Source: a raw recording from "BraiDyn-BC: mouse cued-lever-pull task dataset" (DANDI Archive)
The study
25 water-restricted, head-fixed mice were trained over 15 sessions to pull a lever with the right forelimb within 1 s of a tone and hold it for a water drop, during wide-field cortical imaging.

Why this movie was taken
It is one of many recordings, not chosen for its content; training day 11 (73 of 102 trials rewarded), awake female, VGluT1-Cre::Ai162, 123 days old. GCaMP6s in excitatory neurons reports population calcium, not single cells, through the intact skull. Olfactory bulbs top, visual cortex bottom, left hemisphere left. Left panel: blue-excited fluorescence, fixed contrast. Right panel: blue minus violet dF/F against each pixel's 25th percentile in this clip, -4.6% (black) to +21.3% (white); blood-flow signals may remain on vessels. Each frame averages 9 raw frames (about 0.3 s), so faster events blur; 0 to 59.4 s, spatial scale not recorded. Tones with successful pulls: 3.9, 16.7, 34.8, 47.4 s; water: 4.4, 17.3, 35.4, 47.9 s. Lever pulls also occur outside these trials (e.g. 10.6-11.6, 29.0-29.9, 52.9-53.3 s); licks accompany many pulls. Load-sensor body movement was also logged.

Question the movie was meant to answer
How, if at all, does activity across the dorsal cortex relate in time and place to tone, lever pulls, licking, water and body movement?

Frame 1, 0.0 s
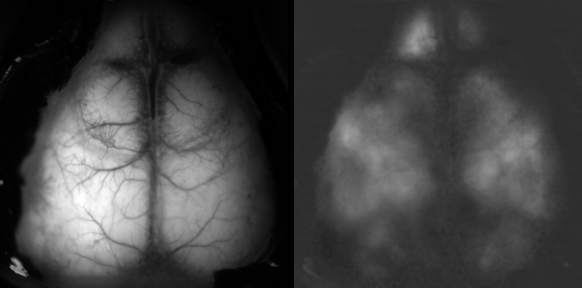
The dorsal cortex of an awake mouse is seen here through intact skull, with both olfactory bulbs in front. Excitatory neurons carry GCaMP6s, which brightens as spiking and synaptic input raise calcium, so each region reports pooled activity of cell bodies and neuropil. Haemoglobin makes the surface vessels and midline sinus dark in raw fluorescence. From other work, frontal motor areas help plan and drive forelimb and tongue movements, somatosensory cortex receives touch and limb feedback, and retrosplenial and visual areas lie behind. Right forelimb control depends mainly on left sensorimotor cortex, but licking and arousal engage both hemispheres. The recording tests whether tone, pull, licking, water and body movement recruit these networks in distinguishable places and order.

The cortex is already active almost 4 s before the first listed tone. Calcium is moderately above each site's low reference across lateral sensorimotor and probably somatosensory cortex on both sides, strongest in a left lateral patch, while midline and most posterior cortex stay near reference. The left olfactory bulb is more active than the right, perhaps reflecting uneven odour or airflow input, though uneven optical access could contribute. No pull or lick is recorded at this point, so ongoing whisking or posture is a likelier driver of the cortical pattern; one frame cannot tell.

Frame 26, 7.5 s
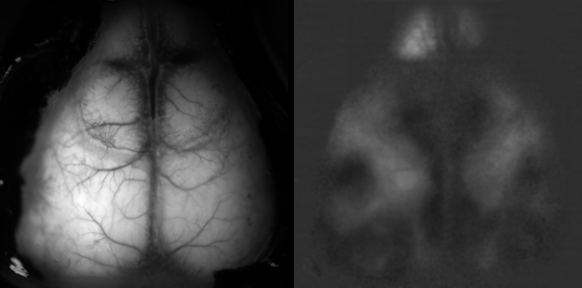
The cortex went through two broad activations separated by a quiet spell, and only the second fits the trial. At 1.2 s, well before the tone, sensorimotor cortex surged in both hemispheres, most strongly in paired medial patches, probably hindlimb and trunk somatosensory cortex; no pull or lick is recorded then, but body movement is about average, so a postural movement could explain this. Movement then falls to about a fifth of average, and by 3.6 s most areas had returned to reference, leaving paired posterior patches, probably visual, active just before the tone.

At 5.1 s, after tone, pull and water, frontal and sensorimotor cortex were active on both sides, with a left medial peak. Pulling, licking and reward arousal overlap here, so spread alone cannot separate them. The bright midline sinus and veins are probably residual blood-volume or motion signal. Frontal activity then drained while the lever stayed pulled to 6.5 s, and probable forelimb cortex strengthened again on both sides at 6.6-7.2 s, around a second pull at 6.9 s made without licks. Activity is modest by 7.5 s, before that pull ends.

Both olfactory bulbs dipped and recovered together, perhaps with changed sniffing; the constant left bias favours uneven optical access or expression over uneven odour input.

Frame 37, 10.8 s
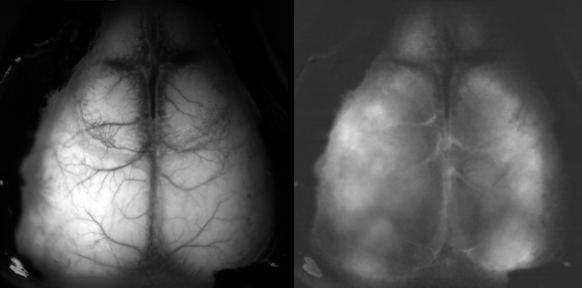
The cortex fell quiet, then reactivated without a tone, beginning at the back and sides before the uncued pull at 10.6 s. By 8.7 s calcium was near reference almost everywhere; paired patches, probably barrel and visual cortex, then emerged, the barrel patches strengthening steadily through 9.6 s. The left barrel region had been a low spot within the earlier activity, so different circuits are now leading. Body movement averaged only a fifth of the session mean from 8 to 10 s, so whisking or rising arousal is a likelier start than gross movement. The medial, probably trunk and hindlimb, patches lag this time.

By 10.2 s activity had spread into frontal and lateral sensorimotor cortex, and at 10.8 s, with the pull and with licking that began at the same moment, it is broad and bilateral, highest in left anterolateral cortex. That suits right forelimb or orofacial drive, though the left side was often stronger before. Since the rise began over a second before the pull, preparation probably contributes. The simultaneously bright sinus and veins suggest some blood-volume or motion signal.

Both bulbs faded while posterior and lateral cortex rose, recovering only as limb cortex became active with the pull.

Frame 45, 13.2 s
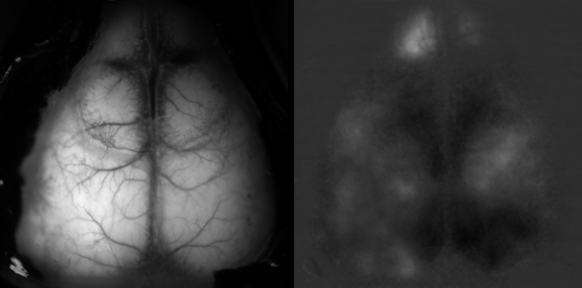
The cortical activity moves medially as the uncued pull and its licking end at 11.6 s, then drains away. Left anterolateral cortex falls from its 10.8 s peak while paired medial patches, probably limb and trunk somatosensory with adjoining motor cortex, strengthen through 11.1-12.3 s. Because they are still rising at 11.1 s, slow GCaMP6s decay alone cannot explain them; limb feedback, lever release or a postural shift could. No water is listed here, so this late medial phase does not require reward, as it might have seemed at 6.3 s.

The left patch leads, fitting right-forelimb input, but after 12.3 s it collapses first and the right outlasts it, so the pull is probably not the only driver. By 13.2 s medial frontal, retrosplenial and right posterior cortex lie below reference, through reduced firing or residual delayed blood-volume signal. The sinus and vein signal has faded too.

Both bulbs keep brightening until 12.3 s, more than a second after frontal cortex peaked, and the left stays high as cortex declines. They trail the cortical bout rather than ignoring it, perhaps because sniffing changes during and after the movement.

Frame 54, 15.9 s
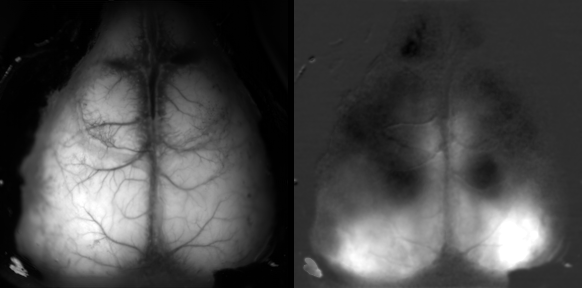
The cortex switches from a quiet sensorimotor state to strong visual and midline activation, all before the 16.7 s tone. By 13.8 s almost every area is below reference. Sensorimotor cortex then sinks further while small paired anterolateral patches, possibly orofacial motor cortex, appear briefly and retrosplenial cortex rises on both sides by 14.4 s. Visual cortex, only patchy at 15.0 s, surges bilaterally by 15.6 s and at 15.9 s reaches about 17% above reference on the left and at least 21% on the right, joined by a medial frontal strip.

The sinus stays darker than the tissue beside it, so this is mainly cortical signal. Two probable trunk or hindlimb patches, active after both pulls, remain below reference. Body movement averaged only a tenth of the session mean from 14 to 16 s, so the switch begins while the mouse is almost still; a quiet-wakefulness event, an eye movement or an unlisted visual stimulus could drive it.

The visual patches at 3.6 s also preceded a tone and also began in a nearly still period, so neither is tone-evoked. Both bulbs dim, falling below reference by 15.0 s.

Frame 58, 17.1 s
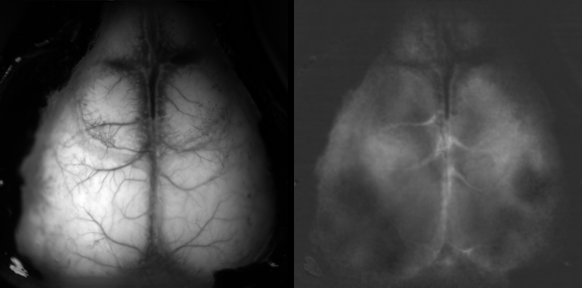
The cortex switches back from a visual state to a sensorimotor one, and this time the switch is tightly timed to the trial. Visual cortex is already collapsing before the tone, losing much of its signal by 16.2 s, while retrosplenial and medial visual cortex outlast it and sensorimotor cortex reaches its lowest level at 16.5 s. By 16.8 s, just after the 16.7 s tone, anterolateral and sensorimotor cortex rise above reference on both sides. Probable trunk and barrel regions lag as low spots.

This onset precedes water at 17.3 s, so tone, pull preparation or the pull itself, rather than reward, probably starts it. By 17.1 s a left patch, probably forelimb sensorimotor cortex, is strong, but right frontal and lateral cortex is equally active, arguing against purely contralateral limb drive. The sinus and veins brighten only then, so blood-volume or motion signal cannot easily explain the earlier rise.

Both bulbs rebound with cortex, perhaps through altered sniffing.

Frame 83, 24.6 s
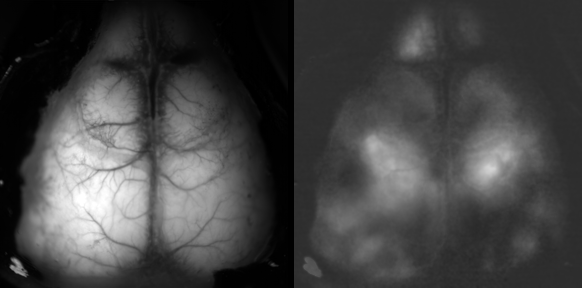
The sensorimotor network completes its post-trial sequence, goes silent, then repeats a similar sequence with no tone or water but with a brief uncued pull and licking. As the rewarded pull is held to 19.5 s, activity concentrates in paired medial patches, probably forelimb, hindlimb and trunk cortex, strongest on the left while visual cortex stays low. The patches strengthen as vessel signal fades, so they are mainly cortical. Licking has stopped by 19.0 s, and both sides peak near 20.1 s, during a second pull from 19.8 to 20.9 s, so limb action or feedback explains them better than consummatory licking.

By 21.0 s they have nearly drained, and at 22.2 s sensorimotor cortex is far below reference while midline cortex is spared. It rebounds just after a momentary pull at 22.8 s, as licking runs from 22.9 to 23.9 s; at 23.4 s activity is broad, with limb cortex strong, a left posterior focus, probably visual, and bright sinus. By 24.6 s, at another momentary pull, the paired patches dominate again, now peaking on the right. This recurrence makes movement likelier than reward as the driver.

Both bulbs stay active through 20.7 s, dim at 22.2-23.1 s and recover with the patches, perhaps through changed sniffing.

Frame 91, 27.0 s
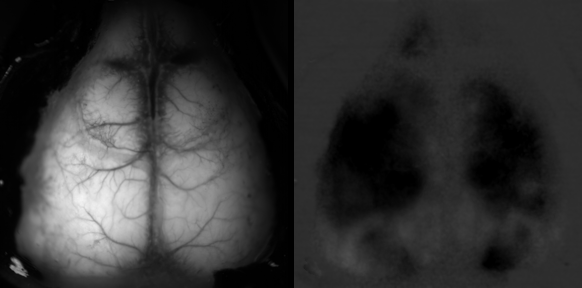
The cortex again switches from sensorimotor to visual activity, but this time the visual episode ends without a tone or listed pull. The paired medial patches are still clear at 24.9 s, then largely collapse by 25.5 s. Left anterolateral activity, perhaps orofacial cortex, strengthens as they fall, so it is renewed local activity rather than residue, while retrosplenial and medial visual cortex lie below reference.

Paired posterior patches, probably visual, are strong by 25.8 s and joined by weaker probable barrel activity at 26.1 s. At 26.4 s visual cortex surges within one 0.3 s step to about 17% above reference on the left and 14% on the right, spreading medially, with retrosplenial cortex rising alongside. By 26.7 s more than half of that signal is lost, most at the original centre on the left, and it has mostly gone by 27.0 s, as sensorimotor cortex sinks deepest while the midline stays near reference.

Body movement averages only a fifth of the session mean from 26 to 28 s, as during the rise at 15.6 s, which favours a still-state event or eye movement over tone anticipation. Lower firing probably contributes to the deep trough, though delayed blood-volume residue might exaggerate it.

Both bulbs fade alongside, the left falling below reference, consistent with altered sniffing.

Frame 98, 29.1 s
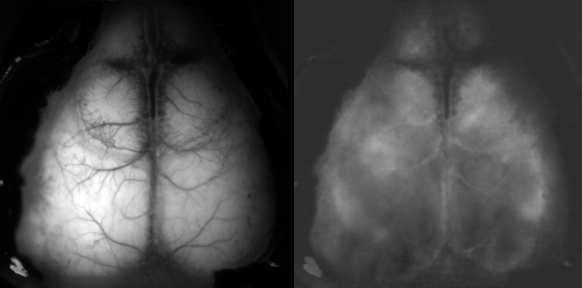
The cortex climbs out of its trough in a midline, frontal and lateral sequence that begins before the uncued pull at 29.0 s. At 27.3 s sensorimotor and much visual cortex lie below reference. Paired retrosplenial strips and a left lateral somatosensory patch rise by 27.6 s, followed by frontal motor cortex on both sides at 27.9 s, about a second before the pull and while body movement averages only a fifth of the session mean, so preparation or arousal is likelier than gross movement. Frontal activity dips at 28.2 s and returns at 28.5 s. Probable barrel patches stand out bilaterally by 28.8 s, while trunk and hindlimb cortex lag; whisking is a possible source.

At 29.1 s, just into the pull and as licking starts, a left patch, probably forelimb sensorimotor cortex, strengthens to about 11% above reference against 8% on the right. This is the clearest fit so far to contralateral limb drive or feedback, superimposed on bilateral activity. The sinus and veins brighten only now, so blood-volume signal cannot explain the earlier rise. Retrosplenial activity, which preceded a visual surge at 14.4 s, here precedes motor activation.

Both bulbs recover only at 28.8 s, after frontal cortex.

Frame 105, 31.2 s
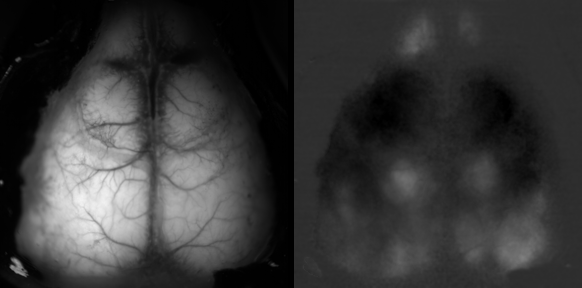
The sensorimotor cortex repeats the lateral-to-medial sequence seen around the 10.6 s pull, again without listed tone or water. During the pull, the left forelimb focus expands by 29.4 s and its peak moves posteromedially into probable hindlimb and trunk cortex by 30.0 s, while a weaker right partner emerges. Contralateral forelimb drive may thus give way to bilateral postural feedback. After the pull and its licking end at 29.9 s, two compact medial patches outlast their surroundings, the left staying stronger. They persist after the sinus signal fades, so they are mainly cortical.

Probable visual cortex rises on both sides by 30.3 s as frontal cortex declines; the right side lasts longer. Its overlap with the limb patches weakens a strict visual-somatomotor alternation. By 31.2 s frontal and lateral cortex lie far below reference, probably from reduced firing with some blood-volume residue.

Both bulbs peak at 30.3 s and remain active as frontal cortex collapses, again trailing the cortical bout, as they did after the 10.6 s pull.

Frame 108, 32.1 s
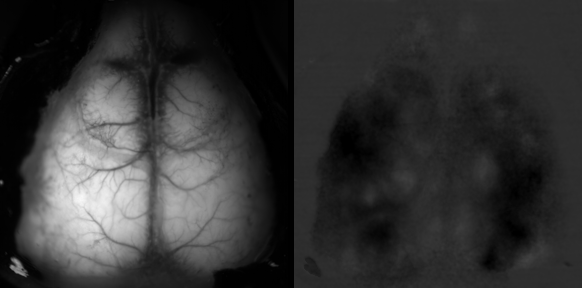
The cortex finishes its post-pull bout by shutting down from front to back, and the front begins to recover while lateral and posterior areas are still sinking. Frontal motor cortex, already deeply suppressed at 31.2 s, is closer to reference on both sides by 32.1 s. The trough meanwhile moves into lateral somatosensory cortex, deepest on the left at 31.8 s, and then into visual cortex. Right visual activity declines steadily from 30.6 s and is below reference by 32.1 s. A fall spread over more than a second could reflect falling activity with slow GCaMP6s decay, though delayed blood-volume residue could deepen its end.

The paired limb and trunk patches fade more gradually, the left losing its lead, probably as postural feedback and residual calcium decline. A faint spot beside the left patch, possibly barrel cortex, appears at 32.1 s.

Both bulbs fade nearly to reference, following the sensorimotor decline with a delay. With the next tone 2.7 s away, nothing here is tone-evoked.

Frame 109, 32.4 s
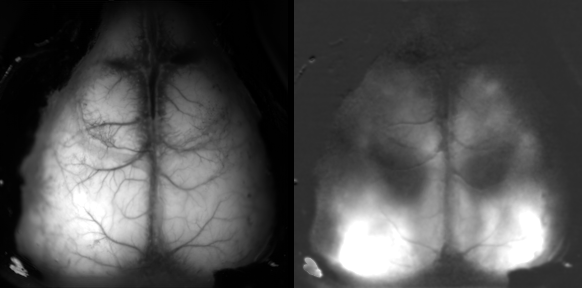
The visual cortex jumps from suppression to its strongest kind of activation within about 0.3 s. Probable visual areas in both hemispheres, below reference at 32.1 s, now exceed 21% above it, widest on the left and most lateral on the right, where a weaker medial band may be a separate visual area. Raw fluorescence also rises by about 20% there while limb and trunk cortex barely changes, so neither the blood-flow subtraction nor a general light change creates it. So abrupt and bilateral a rise suggests a shared, synchronous drive. Body movement averages only a fifth of the session mean from 32 to 34 s, so a still-state event, an eye movement or an unlisted visual input is likelier than gross movement.

Retrosplenial strips and medial frontal cortex rise alongside, while the paired limb and trunk areas stay near reference and now stand out as low spots because their surroundings have risen. This repeats the 15.9 and 26.4 s pattern, restoring visual-somatomotor opposition. Sinus and veins remain darker than nearby tissue, so the surge is mainly cortical.

With the tone still 2.4 s away, it cannot be tone-evoked. Both bulbs stay near reference.

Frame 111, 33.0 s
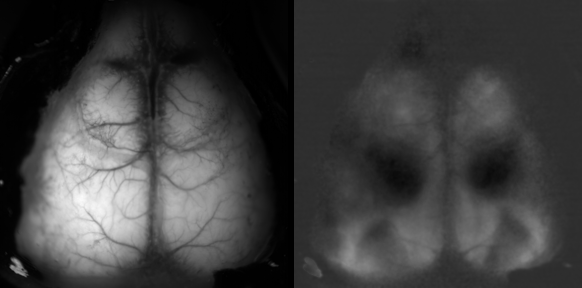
The visual surge proves brief and collapses from its core outward, while limb and trunk cortex goes from relatively quiet to truly suppressed. By 32.7 s the peak centres, probably primary visual cortex, have lost over a third of their signal on both sides but are still about 13-15% above reference. A slightly brighter lateral and posterior rim and medial bands, perhaps higher visual areas, fade more slowly. By 33.0 s both cores are close to reference inside this weak ring. The same hollowing was seen on the left at 26.7 s, so a short synchronous burst followed by neighbouring activity may be a repeated motif, though delayed blood-volume residue could deepen the core.

The paired limb and trunk areas sink well below reference by 33.0 s, so they are no longer low only by contrast with their surroundings. Frontal cortex peaks mildly at 32.7 s, then declines but stays above reference, as do the retrosplenial strips; the suppression is thus regional. Both bulbs stay near reference, the left with a small darker area. The tone is still 1.8 s away.

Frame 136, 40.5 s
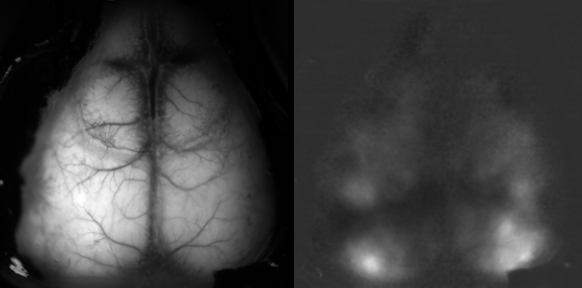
The cortex goes from deep somatosensory suppression into its rewarded-trial sequence, then ends in posterior activation. By 34.2 s, before the 34.8 s tone, the limb and trunk trough has spread laterally toward right barrel cortex, while paired frontal motor foci strengthen and lateral visual patches return; preparation is possible, but without a lever cue it is unproven. The sensorimotor rise begins by 35.1 s, with the pull and before water. At 35.4 s, as water arrives, frontal and sensorimotor cortex are broadly active on both sides, and bright sinus and veins add blood-volume or motion signal.

Activity then concentrates in paired limb and trunk patches, stronger at 38.1 s than at 36.6 s, mainly in forelimb cortex and on the right, although vessel signal fades. Licking ends at 37.3 s, but the lever stays pulled until 39.6 s and body movement is almost twice average from 36 to 38 s, so holding, limb feedback and posture are likelier drivers than licking. Posterior, probably visual, patches coexist with them, again weakening strict alternation.

By 39.3 s the limb patches have largely collapsed, just before release; by 40.5 s visual and smaller probable barrel patches dominate bilaterally, as body movement falls to a fifth of average. Both bulbs stay bright through the cortical collapse, then fade, perhaps with sniffing.

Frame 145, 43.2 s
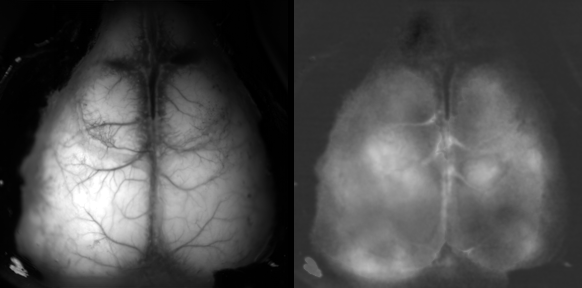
The cortex passes from posterior sensory activity into another sensorimotor bout, with the next tone still over 4 s away. Probable barrel cortex strengthens on both sides by 41.4 s as retrosplenial strips emerge, then outlasts visual cortex, which fades through 42.3 s. Barrel activity also preceded the bouts near 10.6 and 29.0 s; because body movement averages only a fifth of the session mean from 40 to 42 s, whisking or rising arousal, rather than gross movement, may begin this sequence. Probable orofacial cortex dips at 42.0 s, while right limb and trunk cortex is lowest at 42.3 s.

By 42.6 s nearly all dorsal cortex rises within about 0.3 s, together with an uncued pull at 42.5-42.9 s and licking from 42.6 s, so movement and its arousal are the likely shared drive. The sinus is not yet bright, so blood-volume signal is an unlikely main cause. By 43.2 s limb and trunk patches emerge on both sides, broader on the left, as sinus and veins brighten.

The left bulb falls far below reference by 41.4 s, the right only slightly; both partly recover after the cortical rise begins, perhaps as sniffing resumes.

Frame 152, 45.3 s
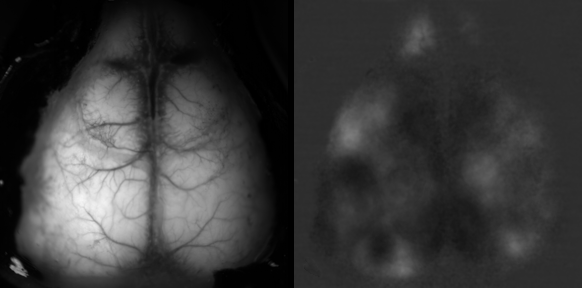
The sensorimotor bout finishes as earlier ones did, concentrating in paired limb and trunk patches and then draining, without tone or water but after the uncued pull of 42.5-42.9 s and licking that ends at 43.5 s. The right patch sharpens by 43.5 s and peaks near 44.1 s, and the left spreads posteromedially by 44.4 s, both after pull and licks have stopped and after sinus and vein signal has faded, so they are mainly cortical and not direct pull or lick activity. Body movement stays slightly above average from 44 to 46 s, so postural or limb feedback is a better fit. The patches collapse by 45.3 s, the right one lasting longer.

Medial frontal and retrosplenial cortex then fall below reference, as does a left lateral patch, probably barrel cortex. Just in front of it, a left anterolateral focus, probably orofacial cortex, strengthens by 45.3 s against this decline, so it is renewed local activity; no lick is recorded, which leaves whisking or jaw movement. Left visual cortex keeps an active medial rim around a sinking core, while most right visual cortex stays low.

The left bulb rebounds strongly by 44.4 s and outlasts the cortical collapse; the right follows weakly.

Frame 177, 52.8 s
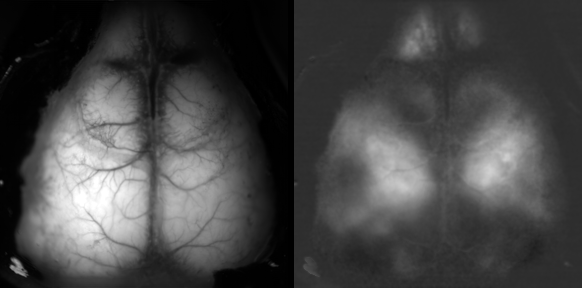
The sensorimotor cortex goes from deep suppression through a rewarded trial into its longest medial activation so far. At 46.5 s, before the tone and with body movement at a third of average, limb, trunk and lateral sensorimotor cortex is far below reference, while the midline strips, small probable barrel patches and a right visual focus stay active.

By 47.7 s, just after tone and pull, most of this area has recovered, but only to just above reference. Frontal and sensorimotor cortex then peak together on both sides at 48.3 s, with water, licking and bright sinus and veins. The left limb and trunk patch leads at 49.2-49.8 s as this pull ends, fitting right-limb feedback. Forelimb cortex dips, then strengthens again on both sides during a second pull at 50.2-51.6 s, when the right patch overtakes the left. Both are strong and broad at 52.8 s, almost 5 s after water, while visual cortex stays low. They outlast the strong sinus signal, and body movement from 48 to 54 s is the highest of the clip, over twice average, so repeated pulling, licking and posture are likelier than lingering reward calcium.

Both bulbs are below reference through 47.7 s, then rebound and stay bright, perhaps with resumed sniffing.

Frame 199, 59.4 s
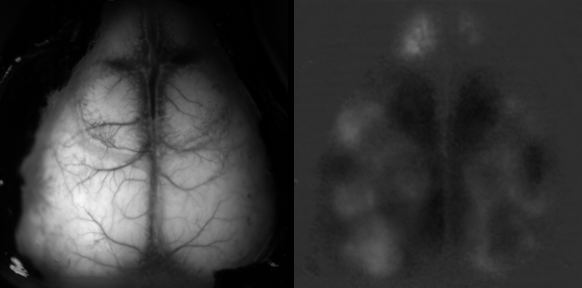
The cortex runs its recurring cycle once more, without a tone or water but with uncued pulls and licks. The limb and trunk patches brighten further during the 52.9-53.3 s pull, peaking at 53.1 s, then by 54.0 s are back near their pre-pull strength, so the pull added a brief increase to an already active state. They mostly drain by 54.9 s as body movement falls from over twice average to below average, favouring posture or movement, while a left anterolateral, probably orofacial, focus lingers.

By 56.1 s that focus has become the deepest trough, and paired visual and small barrel patches dominate. Sensorimotor cortex jumps at 57.0 s, as a pull begins, and at 57.3 s activity is broad and bilateral, with licking recorded, right visual cortex still strong and the sinus bright with some blood-volume signal. The limb patches stand out again at 58.2 s after the sinus fades, then collapse by 59.4 s, leaving medial frontal and retrosplenial cortex suppressed and left orofacial, barrel and visual foci active.

Both bulbs are near reference at 56.1-57.3 s; the left recovers first. Across the minute, this cycle recurs with or without reward, and sensorimotor activity follows body movement, so movement and internal state probably shape it more than tone or water.

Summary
Excitatory neurons across the dorsal cortex fire as regional networks, and GCaMP6s reports their pooled calcium. Over the minute, the cortex moved between sensorimotor and posterior, probably visual, activity. Sensorimotor bouts were broad and bilateral, then usually concentrated in paired medial patches, probably limb and trunk cortex, before draining. They came with rewarded trials (5.1, 17.1-20.1, 35.4-38.1, 47.7-52.8 s) and with uncued pulls and licks (10.8-12.3, 23.4-24.6, 29.1-31.2, 42.6-44.4, 57.3-58.2 s); only the 1.2 s bout had no recorded pull or lick. Frontal or lateral cortex often fell far below reference afterwards, as at 31.2 s, probably through reduced firing with some blood-volume residue. Visual cortex became active between many bouts (3.6, 15.9, 26.4, 32.4, 40.5, 56.1 s), mostly starting when the mouse was nearly still, sometimes with probable barrel cortex. The opposition was not strict, since visual and limb patches coexisted at 31.2 s. The olfactory bulbs trailed sensorimotor cortex by about 0.3-0.6 s, so they were still bright at 31.2 s while frontal cortex was suppressed. The movie ended with medial frontal and retrosplenial cortex suppressed.

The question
The movie answers this partly. Activity relates best to movement: sensorimotor activity averaged over 2 s rises and falls with the load sensor (rank correlation about 0.7), and it was high around every listed pull. Uncued, unrewarded pulls were accompanied by similar bouts, so tone and water are unnecessary. The rises at 16.8 and 35.1 s preceded water, so reward did not start them, although pulls followed tones within about 0.2 s and the two remain inseparable. Activity began about a second before the pulls at 10.6 and 29.0 s, while body movement was low, which suggests preparation, arousal or whisking. The left forelimb focus at 29.1 s best fits right-limb drive or feedback; most activity was bilateral. Late medial patches (20.1, 38.1, 52.8 s) coincided with a repeated or held pull or high body movement, and at 20.1 and 38.1 s licking had stopped. Only four rewarded trials, 0.3 s averaging, overlapping pulls and licks, and movement known only as 2 s means leave these causes unresolved.

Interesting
1. Visual cortex surged synchronously on both sides at 15.9, 26.4 and 32.4 s, and its core faded before its surround by 32.7-33.0 s. Body movement was at a tenth to a fifth of average as each surge rose, and bilateral visual surges of this kind also occur in other mice of the dataset. This could reflect a quiet-wakefulness event, eye movement or unlisted light. Hypersynchrony is less likely but not excluded: in other work such events were typically absent in visual cortex and not seen in mice combining an Slc17a7 (VGluT1) Cre driver with a different GCaMP6 line (PMC5604087). The surges are certain; their cause is not. Full-rate data, pupil and eye video, darkness, and electrophysiology could separate these.

2. Paired limb and trunk patches outlast the rest of the sensorimotor network, even without reward, and persist as vessel signal fades; at 44.1 s they peaked after pull and licks had ended. They may carry postural feedback. I am confident of the recurrence and moderately so of the interpretation. Aligning them to full-rate load-sensor, lick and lever traces, with somatotopic mapping, would test it.

3. Both bulbs dim and rebound together, following sensorimotor bouts with a delay and dim in several still, visual episodes (15.9, 40.5 s). From other work, bulb output neurons lock to the sniff rhythm in awake mice (PMC7378796), so sniffing that changes with movement could drive this. Confidence is good for the pattern and low for the cause. Nasal airflow recording with controlled odour would test it; the left bias may be optical.

